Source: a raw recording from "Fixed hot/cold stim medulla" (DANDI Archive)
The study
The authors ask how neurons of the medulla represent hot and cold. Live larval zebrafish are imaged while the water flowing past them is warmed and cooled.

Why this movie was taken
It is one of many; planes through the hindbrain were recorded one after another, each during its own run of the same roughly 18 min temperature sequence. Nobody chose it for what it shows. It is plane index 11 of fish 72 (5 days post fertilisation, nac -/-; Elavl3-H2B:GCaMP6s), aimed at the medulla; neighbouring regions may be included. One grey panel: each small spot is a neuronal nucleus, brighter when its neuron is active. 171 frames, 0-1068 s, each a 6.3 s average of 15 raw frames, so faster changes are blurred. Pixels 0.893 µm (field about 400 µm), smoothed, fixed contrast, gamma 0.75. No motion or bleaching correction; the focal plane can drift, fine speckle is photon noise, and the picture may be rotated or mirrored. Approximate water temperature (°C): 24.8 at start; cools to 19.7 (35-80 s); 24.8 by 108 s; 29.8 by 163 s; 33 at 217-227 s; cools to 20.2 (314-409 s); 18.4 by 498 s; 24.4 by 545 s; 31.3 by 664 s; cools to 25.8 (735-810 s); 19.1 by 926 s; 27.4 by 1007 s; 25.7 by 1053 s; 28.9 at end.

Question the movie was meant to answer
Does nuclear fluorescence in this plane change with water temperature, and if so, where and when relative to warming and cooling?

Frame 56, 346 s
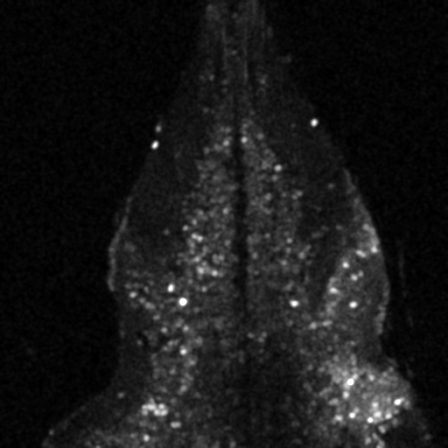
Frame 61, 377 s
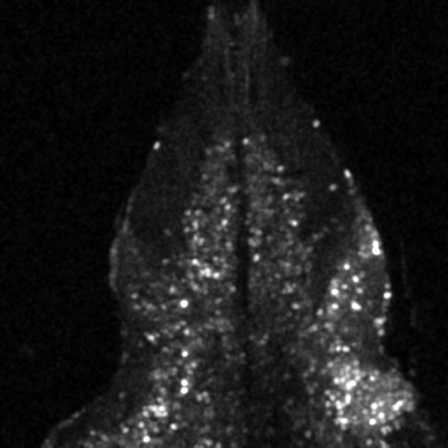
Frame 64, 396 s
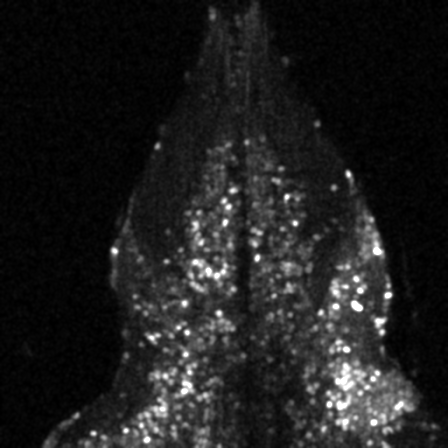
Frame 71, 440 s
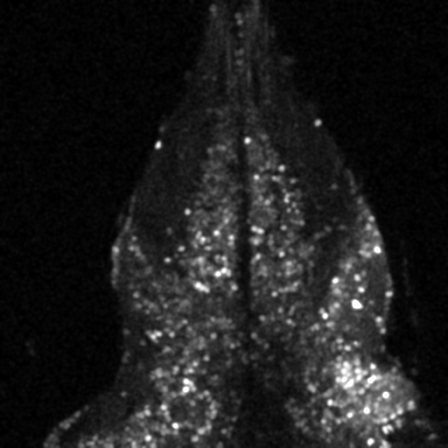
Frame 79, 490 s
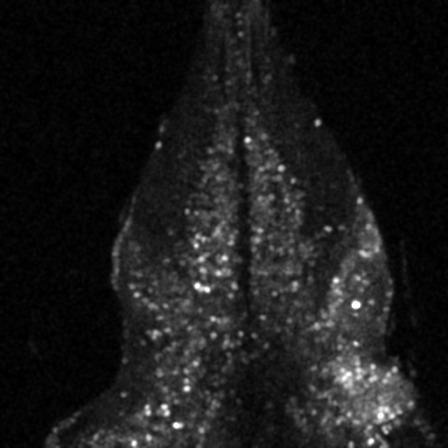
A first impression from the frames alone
Bilateral cold-phase recruitment with strong direction dependence: bright at about 22 °C while cooling, dim at about 21-22 °C while rewarming. Frames: in all three coolings whole regions brighten on both sides. The signal partly subsides once fast cooling ends, although the water stays cold, and collapses within about 10-25 s of rewarming. The same temperature therefore gives opposite states: 396 s and 898 s are bright near 22 °C, while 521 s and 986 s are dim near 21-22 °C. Inference: the population combines an adapting falling-temperature signal with a smaller sustained cold signal and withdrawal or inhibition on warming. Cold also slows calcium clearance and can alter fluorophore brightness (established knowledge). That alone should not decline during a cold plateau or switch off while the water is still cold, but it could inflate the gain.

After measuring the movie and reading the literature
Hindbrain cold signal fades before water rewarms
In larval zebrafish, hindbrain cells on both sides light up as the water cools, and after one long cold spell the same water temperature finds most of these cells brighter on the way down than on the way back up; in two of three fish much of the signal had already faded while the water was still cold.

Not testable here: whether the signal adapts to cold or reports falling temperature. The stimulus has three coolings in which hold time, start temperature and ramp length differ together, and there is no calcium-insensitive marker or depth correction.

What is seen is clear for the long cooling. At 22.5 °C, 282 of 305 cold cells in the main movie are brighter while cooling than while rewarming (3.23 vs 1.31), and 82 of 97 when spots are chosen only from warm images. All five other movies agree: 229/242, 308/326, 148/151, 273/293 and 84/97 cells, from three fish, four movies being one fish. Flat nuclei in the same field do not follow. Left and right sides brighten together, although the lateral cluster is well framed only on the right.

The signal also fades in the cold: 4.19 to 2.19 between 410 and 495 s while water cools slightly further, in 256 of 306 cells. Most cells fade in fish 72 and fish 94, but only 45 of 95 do in fish 71. After rewarming begins the remainder collapses within about 20 s.

The first reader claimed opposite states in all three coolings. That is too broad. Episodes 1 and 3 show 227/316 and 234/300 cells in the expected direction, but a 5-6 s clock lag would cancel both, about the length of one averaged frame. In other movies the first dip is clear in only one of five.

Averaging to 6.3 s, smoothing and a fixed contrast cannot create the long-cooling effect, which is several-fold and spans tens of frames; they do limit the short episodes. My percentile-image selection did inflate the number of cold cells: 337 of 521 there, 127 of 548 from warm images. Tissue shifts with temperature by several pixels, so single-cell amplitudes are uncertain.

Adaptation to cold predicts held-out episodes best in the four fish-72 planes (0.77-0.90, best rival 0.70-0.83) and fish 71 (0.74 vs 0.60), with equally sized grids; in fish 94 cooling rate wins (0.32 vs 0.20). A slowly decaying rate signal also reproduces the large long-cooling difference. I favour adaptation only modestly. How much a cell fades is repeatable in five of six movies, yet the less-fading third still differs by direction, so I withdraw separate sustained and adapting classes. Inhibition by warming is untested.

The nearest paper I opened describes insect cold neurons excited by cooling and inhibited by warming. What remains new is this display across zebrafish hindbrain nuclei. No source paper was found, so its authors may have reported it.

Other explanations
1. Falling-temperature signal plus smaller sustained cold signal (first reader). Not excluded, about 35%. For: cooling rate with slow decay is the best model in fish 94 (0.32 vs 0.20), gives the right episode-2 size in fish 72, and level x rate fits plane 17 best in-sample (0.84). Against: lower held-out fit in fish 72 and 71; slow cooling from 31.5 to 25.8 °C gives only 1.6-1.7x at 790 s vs 3.8-4.4x in deeper cold.
2. Thermometer or clock lag. Sufficient for main-movie episodes 1 and 3 (5-6 s); episode 2 needs 29-34 s in fish 72 and 52 s in fish 94, but only 15 s in fish 71, where lag cannot be ruled out. A static cold curve with a 10 s lag already reaches in-sample R2 0.86 in the main movie, and lagged level alone reaches 0.72 held out. Lag cannot produce the fade in deepening cold.
3. Focus drift. In-plane shift follows temperature, up to 5-6 px; axial drift is likely and was not measured. Against as sole cause: flat and warm-preferring nuclei in the same field do not follow, four depths agree, and the fade occurs with under 1 px shift in the main movie. At 521 s the frame has shifted about 3.7 px relative to 396 s, so some single-cell C/W ratios are surely affected. Below 10% for the population effect.
4. Dye temperature dependence or slow clearance in cold. Shared and monotonic effects should not spare flat nuclei or reverse in others. Below 5% as cause; it may enlarge gain and mask the short-dip difference.
5. Cold depression, arousal or behaviour. Not testable; no behaviour recorded. About 10-15% contribution. 73 of 306 cells keep at least 80% of their rise, which argues against uniform silencing.
6. Bleaching: brightness returns to 3.86 at 925 s; excluded as main cause.

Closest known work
Nearest opened: PMC4843090 (passages). Same: receptor and projection neurons excited by cooling, with receptors inhibited by warming. Differs: insects, review of electrophysiology, no same-temperature comparison. What is left: seeing the same-temperature difference across hundreds of hindbrain nuclei in larval zebrafish, in three fish.
PMC7468449 (opened): review of mammalian cold channels; the passage matched is only a reference title on thermal adaptation through TRPM8. A possible peripheral source, not a test.
PMC5025543 (opened): 18 °C water as a stressor in larval zebrafish; behaviour and cortisol only.
PMC9408333 (opened): gluk2 and cold tolerance in zebrafish; no neural recording.
PMC13121368 (opened): whole-brain activity mapping; cites Palieri et al. 2024 on preoptic temperature navigation, no cold coding.
Recalled, unverified: Haesemeyer et al. 2018 on adapting heat ON/OFF hindbrain cells in zebrafish (id tried was not in the collection), and adapting cooling cells in mouse spinal cord. If correct, they leave little conceptual novelty.

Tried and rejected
Raw region means mixed in whole-field transients. Choosing spots from a 90th-percentile image inflated the cold fraction; repeated with warm-baseline spots. Same-episode choice of adapting and sustained cells is circular; the cross-episode contrast by fixed cut-offs looked clean in the main movie but did not survive thirds in all movies, so it is withdrawn. Unequal model grids were replaced by equal ones; the ranking held in fish 72 and 71 and reversed against rate in fish 94. Axial drift by plane matching was started but gave no readable result. The guessed id in a check was an unrelated paper.

